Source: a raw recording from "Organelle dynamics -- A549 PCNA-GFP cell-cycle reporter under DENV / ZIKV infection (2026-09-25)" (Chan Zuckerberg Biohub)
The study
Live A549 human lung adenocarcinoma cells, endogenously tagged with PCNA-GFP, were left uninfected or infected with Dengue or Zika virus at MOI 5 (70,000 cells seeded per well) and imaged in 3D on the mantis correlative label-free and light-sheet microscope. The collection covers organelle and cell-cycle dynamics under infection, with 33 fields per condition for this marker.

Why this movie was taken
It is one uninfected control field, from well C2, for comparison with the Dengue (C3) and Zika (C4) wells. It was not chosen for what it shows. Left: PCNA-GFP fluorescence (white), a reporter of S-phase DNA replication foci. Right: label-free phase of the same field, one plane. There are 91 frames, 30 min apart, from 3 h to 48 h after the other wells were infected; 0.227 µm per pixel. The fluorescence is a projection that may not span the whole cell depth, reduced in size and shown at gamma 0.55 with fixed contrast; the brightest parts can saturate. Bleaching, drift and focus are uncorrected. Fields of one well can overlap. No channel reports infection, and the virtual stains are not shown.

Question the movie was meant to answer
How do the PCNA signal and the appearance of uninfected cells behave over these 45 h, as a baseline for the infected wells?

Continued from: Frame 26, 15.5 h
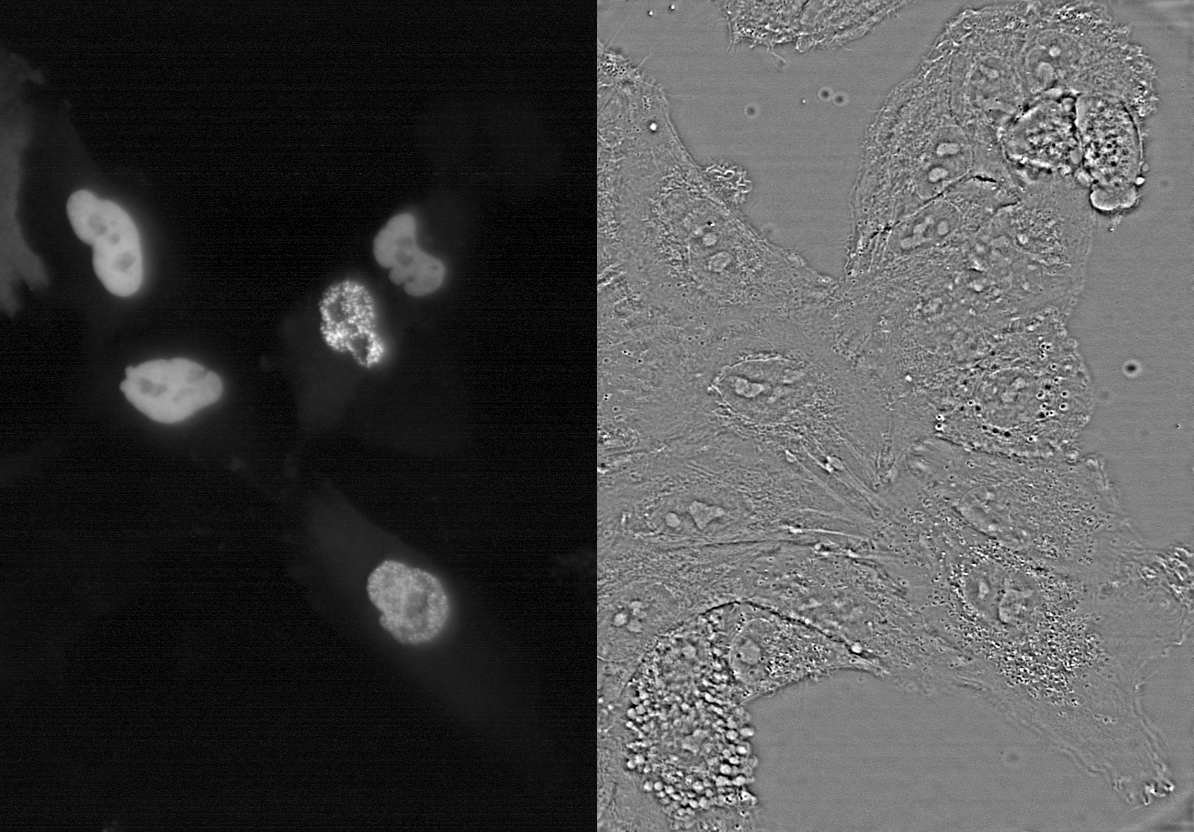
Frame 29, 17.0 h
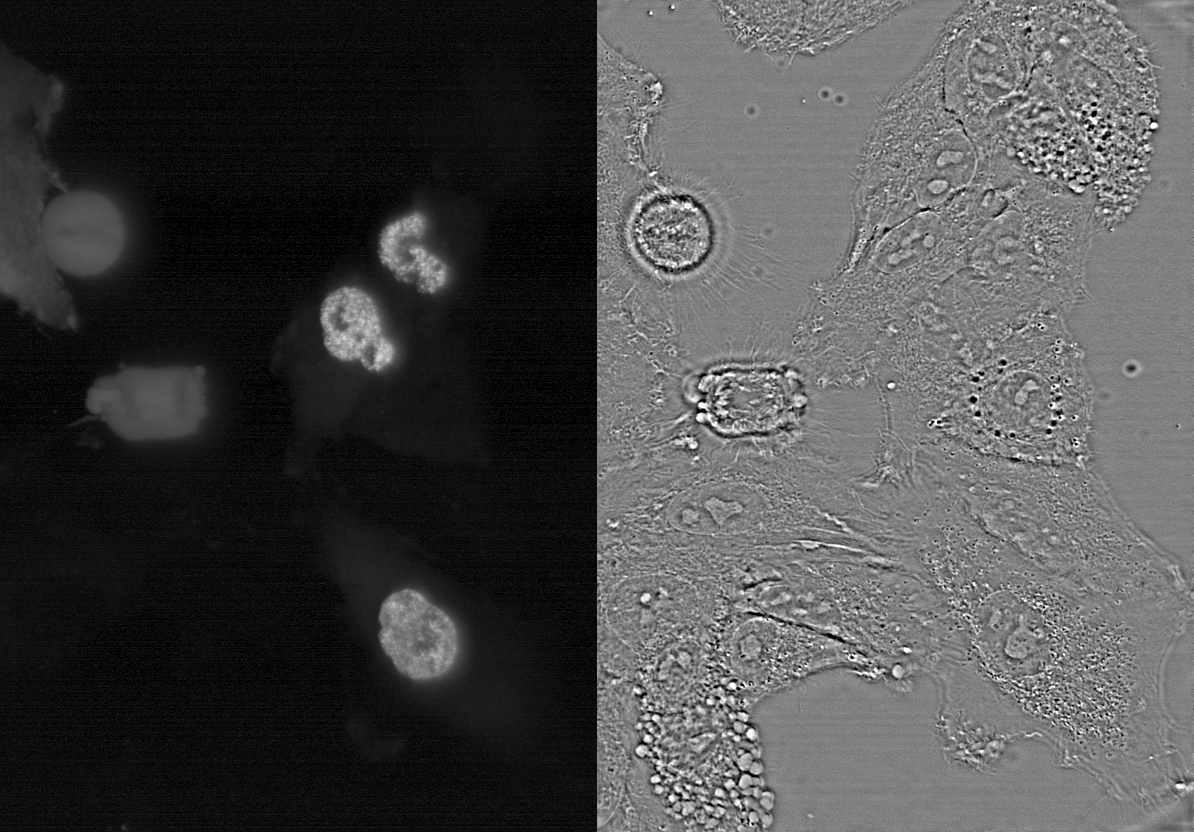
Both edge cells have gone from G2 into mitosis, about 2 to 3 h after their last replication clusters dispersed. In the cell with nuclear protrusions, the nucleolar gaps in PCNA were fading by 16.0 h, as expected when nucleoli disassemble in prophase. By 16.5 h PCNA filled the whole cell, evenly and more dimly, because envelope breakdown let it dilute into the cytoplasm. By 17.0 h two separated dark bands, probably segregating chromosomes that exclude PCNA, mark anaphase in an elongating cell with blebbing poles. Its neighbour follows within about 30 min: round on retraction fibres, with one dark central bar fitting a metaphase plate. This continued near-synchrony strengthens the idea that they are sisters.

The second older daughter entered S by 16.0 h, only about 30 min after its sister, so the two probably inherited a similar G1 state from their mother.

The granule-rich cell's daughters had already flattened considerably by 16.0 h.

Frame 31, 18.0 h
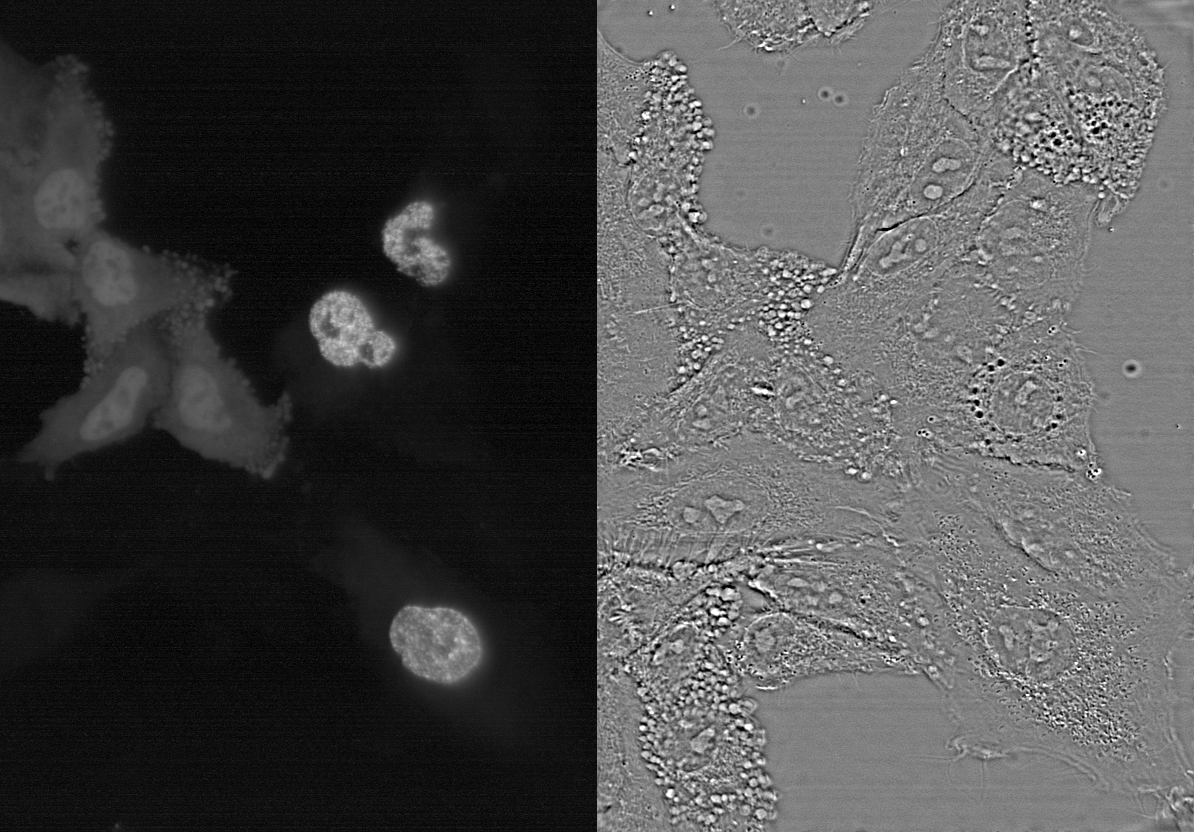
Both edge cells have divided, and their four daughters are rebuilding nuclei in early G1. The anaphase cell led: by 17.5 h both its daughters had oval nuclei already holding more PCNA than the cytoplasm. The metaphase cell's pair had also separated by then, but their nuclei stood out less, keeping the short lag between the two mothers. By 18.0 h all four nuclei are distinct and focus-free, with dark PCNA-poor gaps, probably nucleoli re-forming, so nuclear import has resumed and no replication is under way.

The protrusions on one mother's nucleus have no obvious counterpart in its daughters, suggesting that envelope breakdown and reassembly reset its shape. Large blebs at 17.5 h have shrunk to fringes of small ones as the daughters spread, probably as cortical contractility relaxes.

The two older daughters keep dense S-phase foci, one with a rounder, more pinched nuclear lobe that also replicates. The daughter born at 6.5-7.0 h remains in S after about 7 h.

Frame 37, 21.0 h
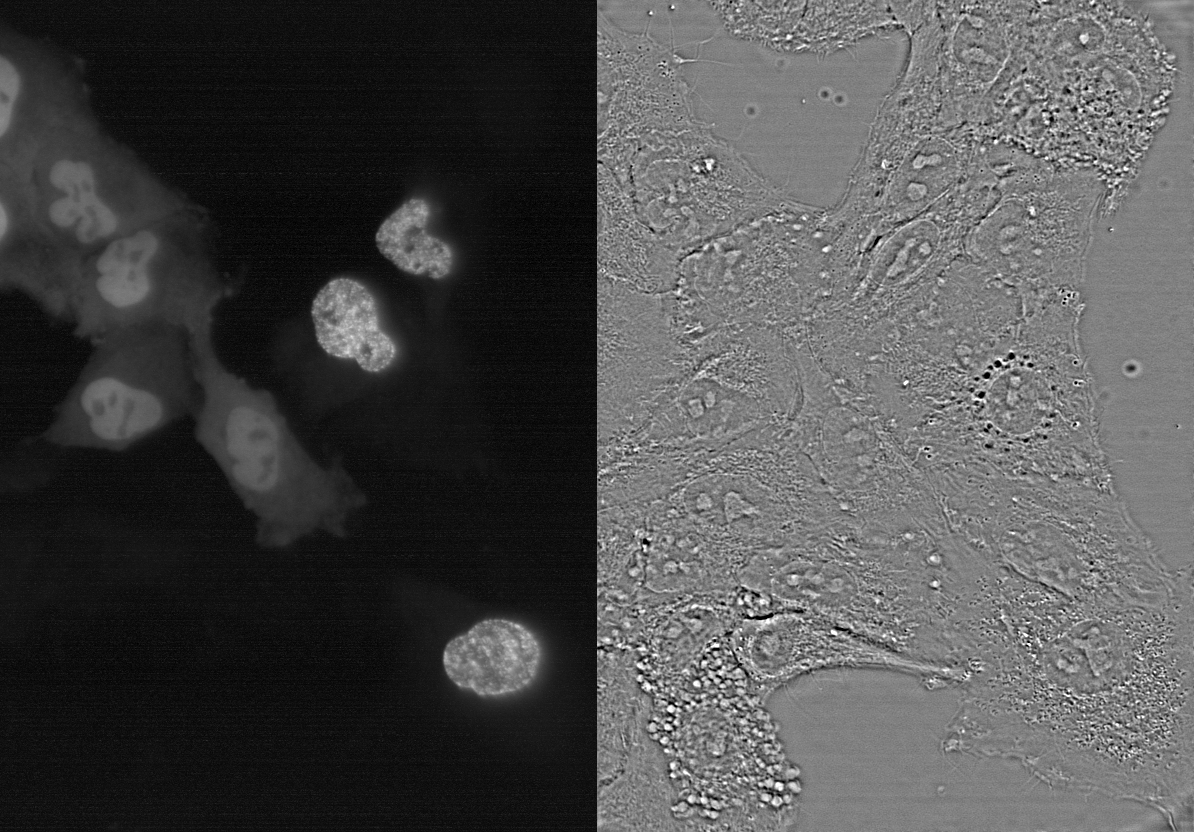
The four daughters born around 17.5 h are settling into G1 and resuming movement. Over 3 h their nuclei have enlarged and brightened relative to the cytoplasm, with sharper nucleolar gaps but no foci, so PCNA is probably still being imported and perhaps newly made, while no replication is visible. Their blebs had mostly gone by 19.0 h, far sooner than the 5 h an earlier daughter took. One then polarised: it sent out a thin protrusion by 19.0 h that became a broad ruffled front, and its nucleus moved forward while a narrow tail still reaches back to its relatives.

The daughter born at 6.5-7.0 h has replicated for about 10 h, and its PCNA now gathers in brighter patches and along the nuclear rim, suggesting mid S. The two older daughters keep dense foci about 5 h into S, including in the pinched lobe.

One lower-edge cell still blebs heavily, so uninfected cells can do this for many hours without visibly breaking up.

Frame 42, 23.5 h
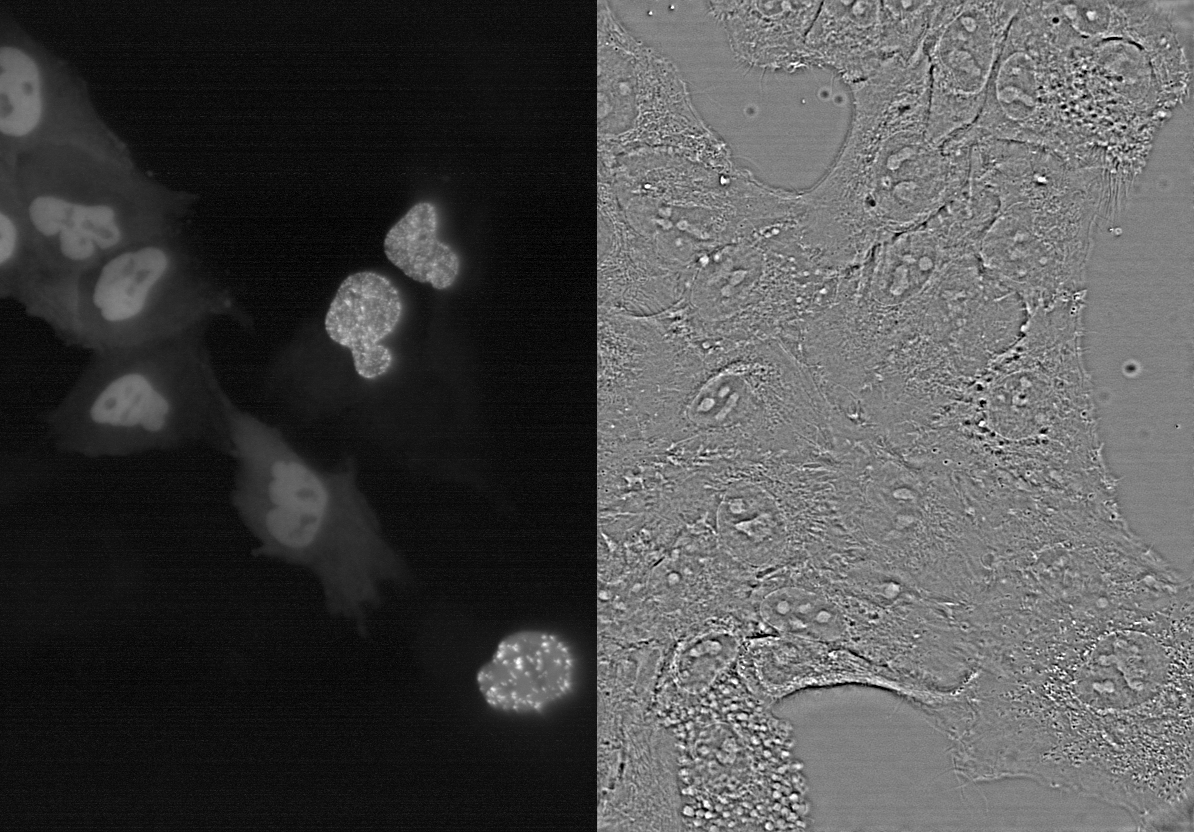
The daughter born at 6.5-7.0 h has passed from mid into late S phase. At 21.5 h its PCNA outlined the nuclear rim and nucleolar borders, the mid-S pattern. By 22.5-23.0 h it had gathered into large, bright clusters, and by 23.5 h only scattered bright foci remained over a smooth, brighter nucleoplasm. Most forks have probably finished and released their clamps into the free pool, leaving the last heterochromatin domains to copy. Replication has lasted about 12.5 h, so its short G1 did not bring a short S.

The two older daughters, about 8 h into S, keep many fine foci. One nucleus's lobe is now joined by a narrower neck yet still replicates, so the constriction does not block synthesis there.

The daughters born around 17.5 h still show no foci after 6 h, already a longer G1 than the earlier newborn's 4 h. The polarised one keeps migrating: its front breaks into pointed protrusions, its nucleus follows and its tail thins. The lower-edge cell still blebs without breaking up.

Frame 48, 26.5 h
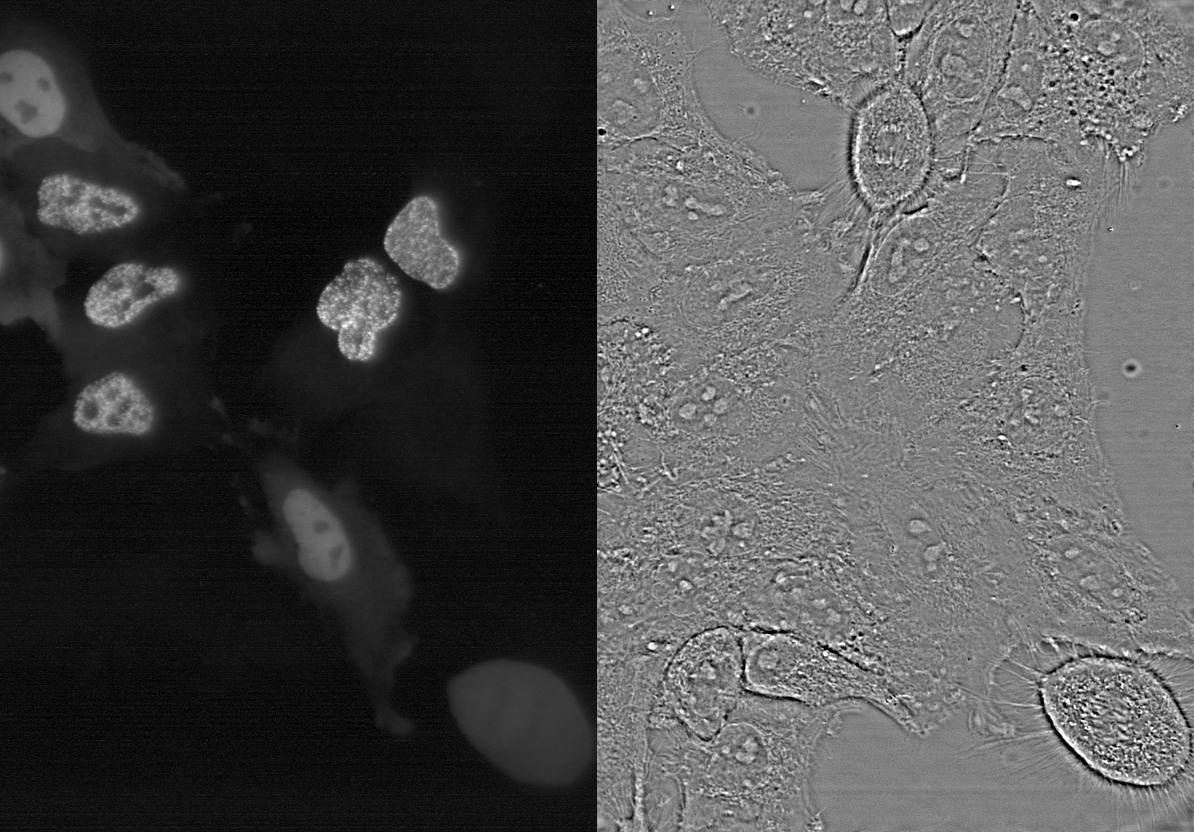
The daughter born at 6.5-7.0 h has completed a whole cycle and is in mitosis about 20 h after birth. Its last replication clusters vanished between 23.5 and 24.0 h, leaving diffuse PCNA with clear nucleoli through a G2 of about 2 to 2.5 h. By 26.5 h the cell is rounded on retraction fibres and PCNA fills it evenly, so the envelope has broken down. The phases run roughly 4 h G1, 13 h S and 2 h G2.

Three nuclei of the edge family, probably daughters born around 17.5 h, entered S: one by 24.5 h, two by 25.0 h, after about 7 h of G1. Their polarised relative remains focus-free. It kept migrating, and its tail has broken up, leaving PCNA-containing fragments behind.

The two older daughters are still replicating after about 11 h. The persistently blebbing lower-edge cell flattened between 25.0 and 25.5 h, so its prolonged blebbing was reversible. A PCNA-poor cell in the main cluster has rounded, probably for mitosis.

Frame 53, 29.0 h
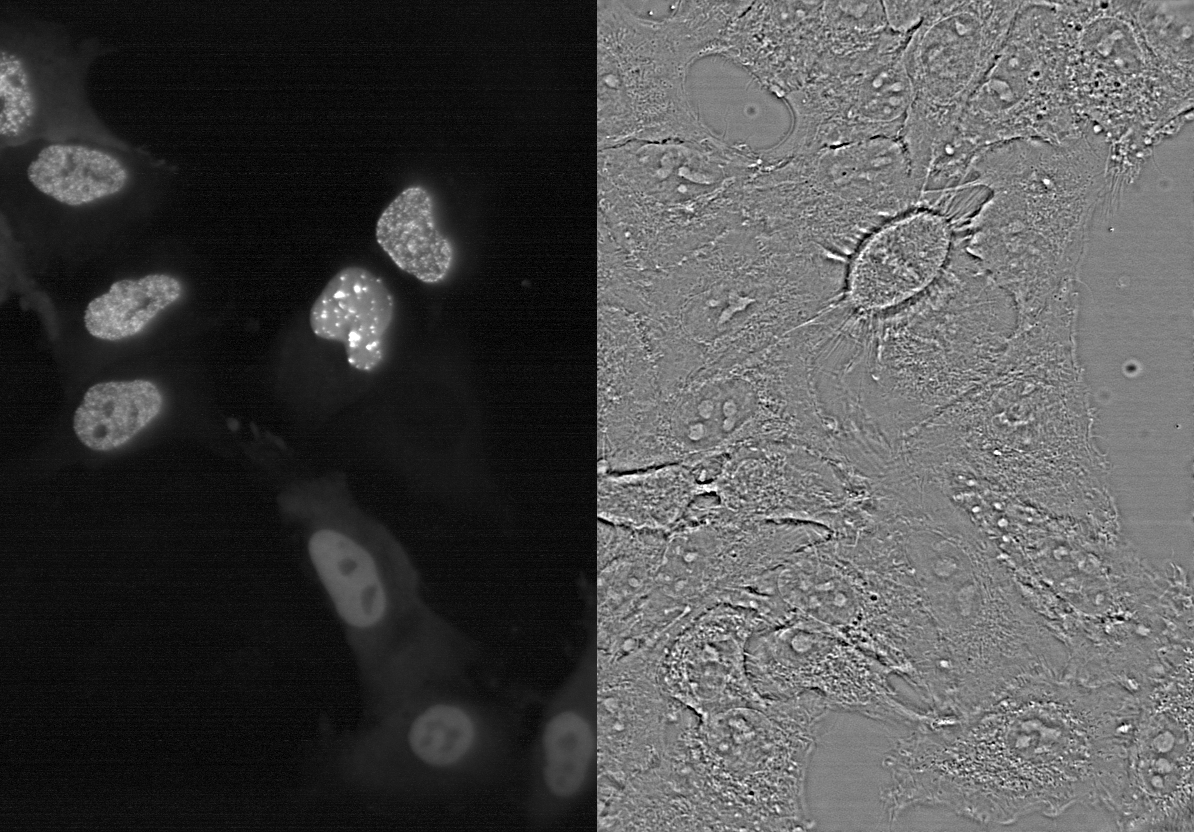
The pinched-lobe older daughter is now finishing DNA replication, while its sister, which entered S within 30 min of it, lags behind. From 27.0 h its fine PCNA foci gave way to larger clusters against darkened nucleoplasm, in the lobe too. By 29.0 h only scattered bright foci remained over a smooth background, probably the last heterochromatin domains, after about 13 h of S. Its sister still holds many fine foci, so a shared start does not fix the pace of replication.

The mitotic cell divided by 27.0 h. Its daughters already had PCNA-enriched nuclei, and their blebs were largely gone by 28.0 h. They remain focus-free in early G1. Another nucleus, diffuse at 26.5 h, carried clear foci by 28.5 h, so it has probably entered S. The polarised cell stays focus-free about 11.5 h after birth, while three relatives replicate.

One PCNA-poor cell has rounded with a bar fitting a metaphase plate, and another appears to have divided. Spreading neighbours are closing a gap in the main cluster.

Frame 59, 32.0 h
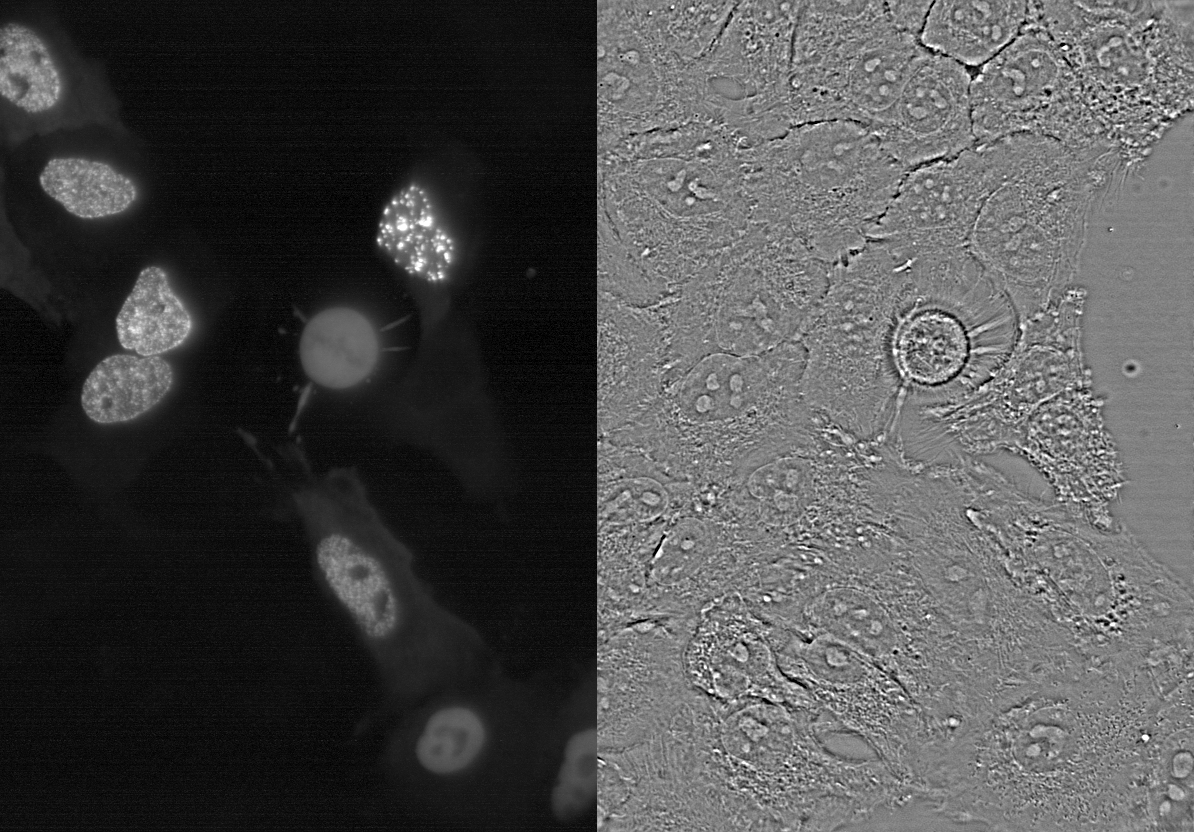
The pinched-lobe older daughter has gone from the end of S phase into mitosis. Its last clusters vanished between 29.0 and 29.5 h, and PCNA stayed diffuse around dark nucleoli until 31.0 h, a G2 of about 2 h. At 31.5 h PCNA was spilling into the cytoplasm while still concentrated in the nucleus, so envelope breakdown was caught partway. By 32.0 h the cell is round on retraction fibres, with a faint central bar that may be the metaphase plate. The lobe did not prevent mitotic entry. Its sister only now shows large late-S clusters after about 16 h of replication, so it lags by at least 3 h.

The polarised migrating cell was not arrested: foci emerged by about 30.5 h, after roughly 13 h in G1, nearly twice its relatives' 7 h. The daughters born by 27.0 h remain focus-free.

PCNA-poor cells keep dividing. One by the open space was pinching at 30.5 h and became two blebbing daughters by 31.0 h, which are now flattening. Neighbours continue closing the gaps.

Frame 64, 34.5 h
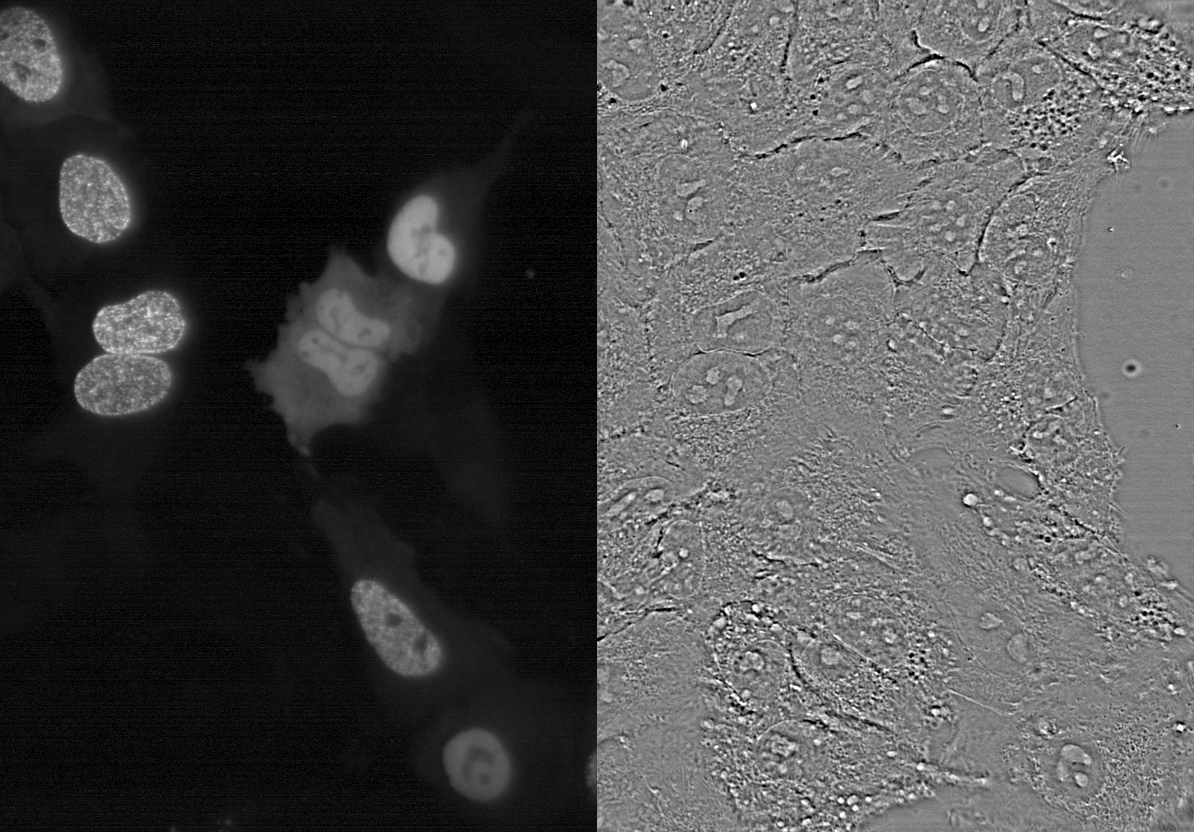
The pinched-lobe cell has completed mitosis, and its daughters are in early G1. They had separated by 32.5 h with PCNA throughout both cells. By 33.0 h each had a PCNA-enriched nucleus, so envelope re-formation and import took 30 min or less. By 34.5 h the paired nuclei are larger, with clear nucleolar gaps and no foci, while the cells lie flat side by side. Their lobed outlines suggest that an odd nuclear shape can arise again at reassembly, though the mother's narrow-necked lobe has not reappeared.

Its slower sister finished S abruptly. The large clusters at 32.0 h were down to a few spots by 32.5 h and gone by 33.0 h, leaving bright, diffuse PCNA as clamps were released. It replicated for about 17 h, against about 14 h for its sister, and is now in G2.

The touching edge-family nuclei show more rim and patchy PCNA after about 10 h of S, suggesting mid S. The migrating relative also keeps replicating. Of the two daughters born by 27.0 h, the one at the field's margin showed foci by 34.0 h, about 7 h after birth. The one still fully in view remains focus-free at about 7.5 h, already beyond its mother's 4 h G1.

